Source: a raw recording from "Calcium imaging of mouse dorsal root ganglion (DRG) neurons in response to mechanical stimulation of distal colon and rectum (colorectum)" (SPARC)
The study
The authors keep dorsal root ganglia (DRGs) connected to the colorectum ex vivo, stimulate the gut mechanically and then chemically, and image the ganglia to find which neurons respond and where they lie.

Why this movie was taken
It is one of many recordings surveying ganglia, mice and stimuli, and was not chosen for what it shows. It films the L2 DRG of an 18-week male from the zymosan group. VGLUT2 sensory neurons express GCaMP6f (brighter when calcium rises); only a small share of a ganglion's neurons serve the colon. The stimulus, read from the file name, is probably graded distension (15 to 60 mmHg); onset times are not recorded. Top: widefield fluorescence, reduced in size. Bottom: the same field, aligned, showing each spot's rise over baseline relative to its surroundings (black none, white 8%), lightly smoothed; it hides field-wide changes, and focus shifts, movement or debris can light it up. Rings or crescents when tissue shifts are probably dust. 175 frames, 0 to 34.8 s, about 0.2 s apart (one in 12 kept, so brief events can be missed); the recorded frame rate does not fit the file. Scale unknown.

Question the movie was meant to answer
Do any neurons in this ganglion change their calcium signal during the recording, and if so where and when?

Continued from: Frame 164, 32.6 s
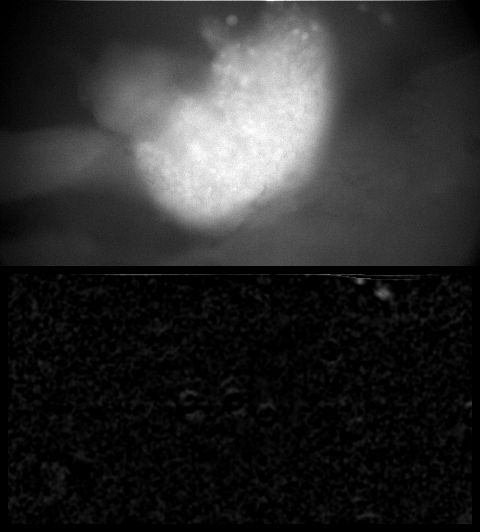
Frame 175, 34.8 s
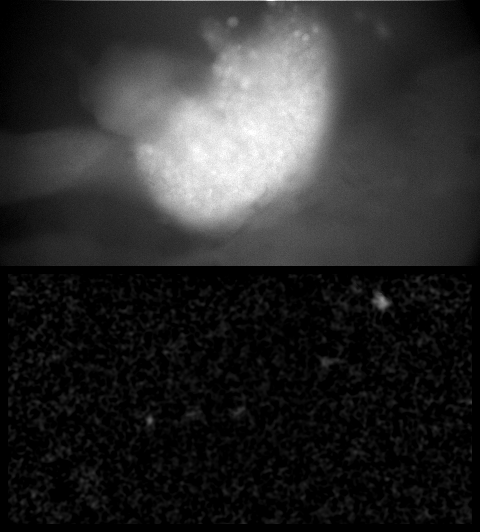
Another L2 neuron brightens just as the recording ends. A compact spot emerges at the ganglion's margin beside the strand, faint at 33.6 s and rising to about 3% above its surroundings by 34.8 s. It lies on a bright, cell-like profile, lacks a dark partner, and grows while the ganglion is almost still, so a spike burst loading one soma with calcium is the best reading. The same profile also brightens late in a separate shear recording of this field, with the tissue at rest, which argues against an artefact of movement at a bright border. The rise starts about a second and a half after the last release. It could be a late off-response, but spontaneous firing is simpler, and its decay is never seen.

The outer-edge mark returns faintly, as before. The loose patch is displaced at 34.0 s and flares beside a dark gap, gives way to scattered streaks at 34.4 s, then returns by 34.8 s, again reporting motion.

The recording therefore offers three somata: this one, the lower one near 25 s, and the one beside the notch from about 26 to 32 s. None follows a distension step from start to finish, and deep or subtle responses remain possible.

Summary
VGLUT2 sensory neurons in the L2 ganglion should report gut stretch as spikes that travel to the soma, open voltage-gated calcium channels and brighten GCaMP6f. The stimulus itself shows in the tissue. The ganglion is pulled outward four times in one direction, starting near 7.8, 14.2, 20.6 and 27.0 s, each excursion lasting about five seconds and the peaks growing roughly 1 : 1.5 : 3.3 : 5.4. This matches the four 5 s steps of 15 to 60 mmHg used in a related preparation (PMC6513768), and similar timed excursions occur in other distension recordings but not in a shear recording of this field. Most somata stay quiet throughout. Dust crescents and the loose patch outside the ganglion follow the motion.

Three soma-sized signals stand out. A lower-ganglion soma rises at 24.6 to 24.8 s, stays up to 25.6 s through the third release at 25.4 s, and decays by about 27 s. A soma beside the notch rises slowly from about 26 s, holds near 2.5% and falls after 31 s. A soma at the margin beside the strand rises from 33.6 s to the end.

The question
Yes: three neurons probably change their calcium signal, but none is clearly driven by distension. The lower one (see 25.2, 25.4 and 26.6 s) brightens four seconds into the third step and does not respond to the fourth; in the shear recording the same soma bursts repeatedly, twice in still tissue. The one beside the notch (about 26 to 32 s; see 30.2 and 31.8 s) overlaps the strongest step, but starts about a second early and fades before the release. The margin one (33.6 to 34.8 s; see 34.8 s) follows the last release, and also brightens in the shear recording at rest. No group of neurons responds together, and the larger bright marks at 27.4 s are dust. A broader, weak rise at the outer edge near 30 s is unresolved. Brief, deep or field-wide changes could have been missed.

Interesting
1. The ganglion's movement dates the stimulus. The size of each excursion probably reflects how far the gut expands and pulls the nerve. The first excursion fades before its five seconds are over, perhaps because the gut wall yields. I am confident of the timing and less so of the mechanics; recording pressure beside ganglion position would test it.

2. The lower soma and the margin soma are probably spontaneously active. Inflammation raises spontaneous calcium transients in sensory ganglia in other work (PMC11017743), so zymosan could contribute, but these cells may not serve the colon at all. Confidence in the calcium rises is good, in their cause low. Comparing saline mice, long unstimulated recordings and blocking conduction in the nerve would separate these.

3. The soma beside the notch fires, if it does, mainly during the strongest step. It could be a high-threshold afferent already discharging before the step, or a chance burst. I have moderate confidence in the calcium rise and little in a link to stretch. Repeating the 60 mmHg step several times at full frame rate, with tracing from the colon, would decide.

